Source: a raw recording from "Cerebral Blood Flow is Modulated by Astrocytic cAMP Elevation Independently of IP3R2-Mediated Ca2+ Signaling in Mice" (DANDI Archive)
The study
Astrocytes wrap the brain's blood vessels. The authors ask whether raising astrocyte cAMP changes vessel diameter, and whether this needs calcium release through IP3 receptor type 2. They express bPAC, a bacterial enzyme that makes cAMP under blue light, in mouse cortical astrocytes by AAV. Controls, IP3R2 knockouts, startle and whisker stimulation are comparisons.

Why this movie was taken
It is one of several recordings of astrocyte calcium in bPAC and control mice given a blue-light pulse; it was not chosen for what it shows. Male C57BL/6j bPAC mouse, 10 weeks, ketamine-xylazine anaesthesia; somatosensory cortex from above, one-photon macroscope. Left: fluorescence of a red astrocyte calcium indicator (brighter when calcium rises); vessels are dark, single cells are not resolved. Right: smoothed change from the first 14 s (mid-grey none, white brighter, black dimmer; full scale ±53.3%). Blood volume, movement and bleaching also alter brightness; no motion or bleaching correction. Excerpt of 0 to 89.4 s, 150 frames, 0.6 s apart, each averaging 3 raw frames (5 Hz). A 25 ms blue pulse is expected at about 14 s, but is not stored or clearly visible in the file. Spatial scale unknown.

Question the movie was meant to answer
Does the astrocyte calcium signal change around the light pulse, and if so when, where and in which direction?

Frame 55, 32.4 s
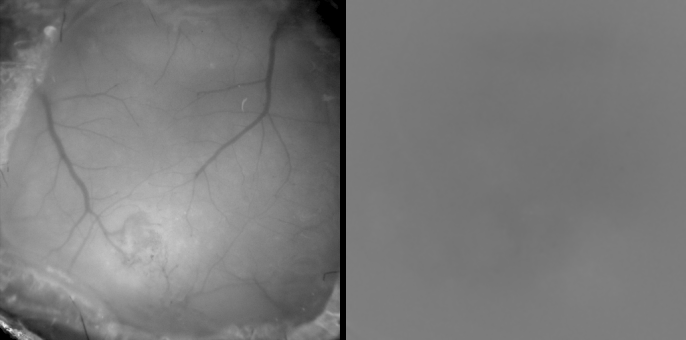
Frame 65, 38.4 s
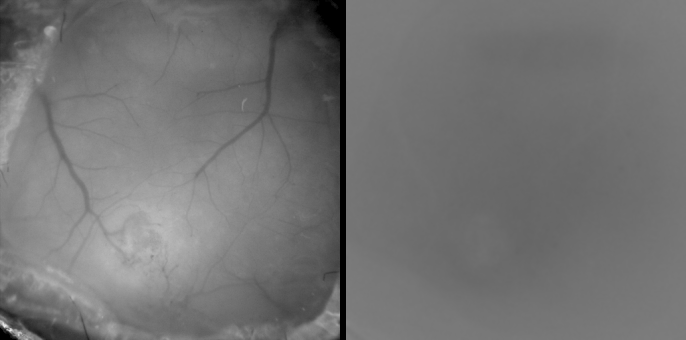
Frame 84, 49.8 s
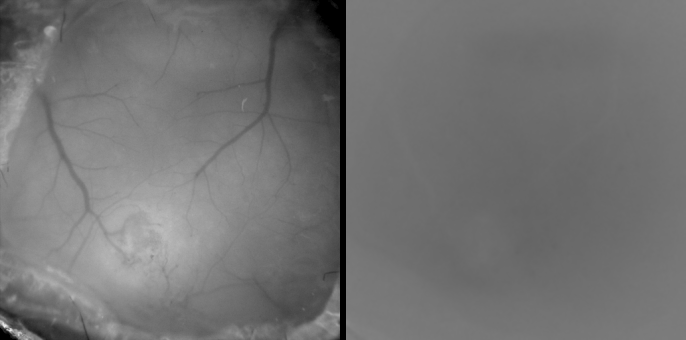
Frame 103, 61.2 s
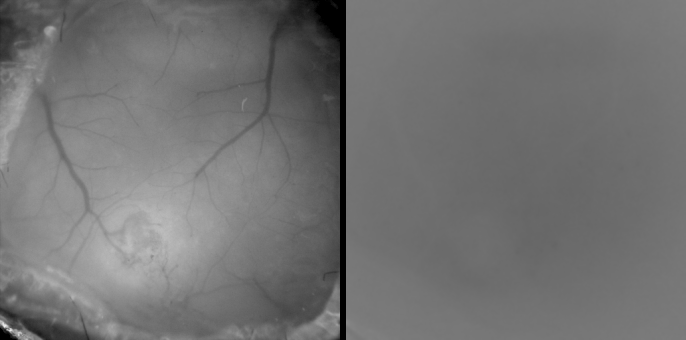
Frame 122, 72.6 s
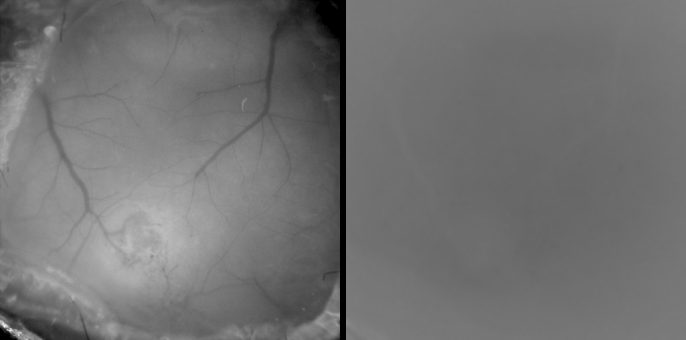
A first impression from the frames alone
A long-lasting dip follows the map of the earlier calcium rise. The signal falls below its pre-pulse level at about 30 to 32 s, is lowest at about 44 to 47 s (about 11% below baseline in the strongest responders) and has hardly recovered at 89.4 s. The mottled patch, which rose least among its neighbours, also dips least and reverses its contrast. Uniform bleaching would not copy the response map. Inference: calcium held below rest with stores refilling, a lasting local increase in blood absorption, or faster bleaching of bright calcium-bound indicator. The blood option matters because it could be an unresolved vascular response, which is what the study is about.

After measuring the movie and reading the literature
Brain glow dips after the calcium surge
After a light pulse expected to raise cAMP, the astrocyte calcium signal surged and then fell below its starting level in all five recordings of mice with the enzyme, but how long the dip lasts and whether it is calcium, blood or dye are not settled.

The cause is untested: there is no calcium-insensitive label, haemoglobin channel or pH measure, and the excerpt covers only raw frames 255-704 of 1600, so later recovery is unseen.

What is seen: after a large rise in a red astrocyte calcium signal, the signal falls below its starting level. In the main movie the strongest-responding fifth crosses baseline at 30.6 s and bottoms at -10.4% at 43.2 s. A dip at 42-47 s survives two kinds of drift correction in 5 of 5 bPAC recordings, from at least two mice, though it is only 1-2% in two of them. The 1 control has no rise and no step, only slow fading.

The reader's map argument needs narrowing. The broad match (r = -0.93) is not specific: rise maps of other recordings, and even the control's fading, show similar broad patterns. Specific is the fine pattern, a few pixels across, where each of the 5 bPAC recordings is best predicted by its own rise map (-0.34 to -0.62; other subjects -0.03 to -0.21). The two recordings of one subject nearly swap (-0.53, -0.37), so the pattern is fixed anatomy: labelled cells or fine vessels. The mottled patch merely responds less, with the same dip/rise ratio as its surroundings.

Persistence is not established. Removing each location's own pre-pulse trend abolishes the main dip by 84-89 s; subtracting the control leaves -5.7%, but turns two other recordings positive.

Blood is the main rival, because the study's title says cAMP modulates blood flow and blood can change label brightness (PMC12119086). Resolved vessels did not widen during the dip, with a method that recovers an imposed 3% change. Against my reading, vessels darkened relative to tissue during the peak in 5 of 5, more than in the control, and unresolved capillaries or arterioles could carry the effect. Ordinary bleaching predicts at most 0.5%, unless most resting light is background. Raw recovery, which bleaching cannot give, occurs clearly in only 3 of 5. An R-GECO-like sensor could enter reversible dark states (PMC3586699), and the indicator is unnamed.

I commit to a label-linked undershoot on slow fading (about 60%); calcium truly below rest is about 35%. The nearest opened work, PMC10487464, elevates astrocyte calcium by Gq and describes no undershoot in the passages read. The source paper could not be read and may plot this. Repeating the pulse with a calcium-insensitive red label would decide.

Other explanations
1. Blood volume, about 30%. FOR: the study's title says astrocyte cAMP modulates blood flow; blood changes can dim a calcium-insensitive label (PMC12119086); vessel contrast rose at 22-25 s by 5.7-9.7% in 5 of 5 bPAC recordings against 0.8% in the control. That may only reflect brighter tissue beside less responsive vessel pixels, or real filling; not separable here. AGAINST: during the dip (43.8-46 s) vessel width was 0.988-0.998 of baseline in 5 of 5 (control 0.994) and contrast fell to 0.955-0.988 (control 0.997). The width method recovers an imposed 3% widening as 2.7-3.0%, so a pooled 3% dilation of the resolved vessels should have shown. A 1-2% narrowing by the end occurs in 25 and 14. LIMITS: veins and arteries are pooled; capillaries and small arterioles are unresolved and could carry the effect.
2. Bleaching. Light-proportional bleaching would add 0.48% in the main movie and 0.02-0.18% in the others. This assumes resting light is mostly indicator; if only 5-10% is, the number rises 10-20-fold and reaches the main dip. Pre-pulse rates vary about 6-fold while the raw dip/rise ratio varies under 2-fold. Main cause about 10%; main source of the late tail, likely.
3. Reversible dark state, blue-light switching or acidification, about 20%. R-GECO1 photoactivates and bleaches reversibly (PMC3586699); the indicator here is unnamed. No step in the 1 control argues against direct blue-light switching, not against a calcium-dependent dark state. Acidification untested. These shares overlap with the label-linked reading, which includes rival 3.
4. Movement or processing, under 3%: 0.00 px shifts. Averaging 3 frames, resizing, smoothing and fixed contrast cannot create a dip lasting tens of seconds. Clipping distorts the peak, not the dip. The pulse time is assumed, not stored.

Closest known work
Nearest opened: PMC10487464: blue light in Opto-alpha1AR mice raises astrocyte calcium for about 30 s without added arteriole dilation; warns that blue light itself may be vasoactive under ketamine-xylazine. Same kind of optogenetic preparation; Gq rather than cAMP, and the passages read describe no undershoot. Left as possibly new: a dip after the surge in bPAC mice.
PMC8019746 (passages): astrocyte Gq stimulation lowers NEURONAL calcium activity for 1-2 min.
PMC12119086 (passages): GFP brightness changes with blood in two-photon and widefield imaging; no cAMP manipulation.
PMC3586699 (passages): R-GECO1 photoactivation and reversible bleaching.
PMC12440239 (passages): ChR2-driven astrocyte calcium; mentions modelled store depletion, no undershoot in the passages.
PMC13355343 (passages): calcium-cAMP crosstalk in olfactory bulb astrocytes.
PMC7068654 (passages): resting calcium predicts event size.
PMC6981284, PMC4804173, PMC12490766 (passages): no matching undershoot in the passages.

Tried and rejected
Uniform bleaching for the onset of the dip: rejected; the control only drifts while the main movie falls at -0.77 %/s from 30 to 42 s (this includes the tail of the rise).
Minute-long persistence as a firm finding: rejected; it depends on the correction.
Broad rise-dip correlation as proof: rejected; other subjects' rise maps and the control's fade give similar broad correlations.
'The patch is special': rejected; its dip/rise ratio matches the ring.
Pooled dilation of resolved vessels during the dip: not found, with a method that detects an imposed 3% change.
Light vessel lines in late maps as a vascular response: set aside; fainter ones occur in the control.
SVD: first component 97-99% of variance, dominated by the rise, not decisive.

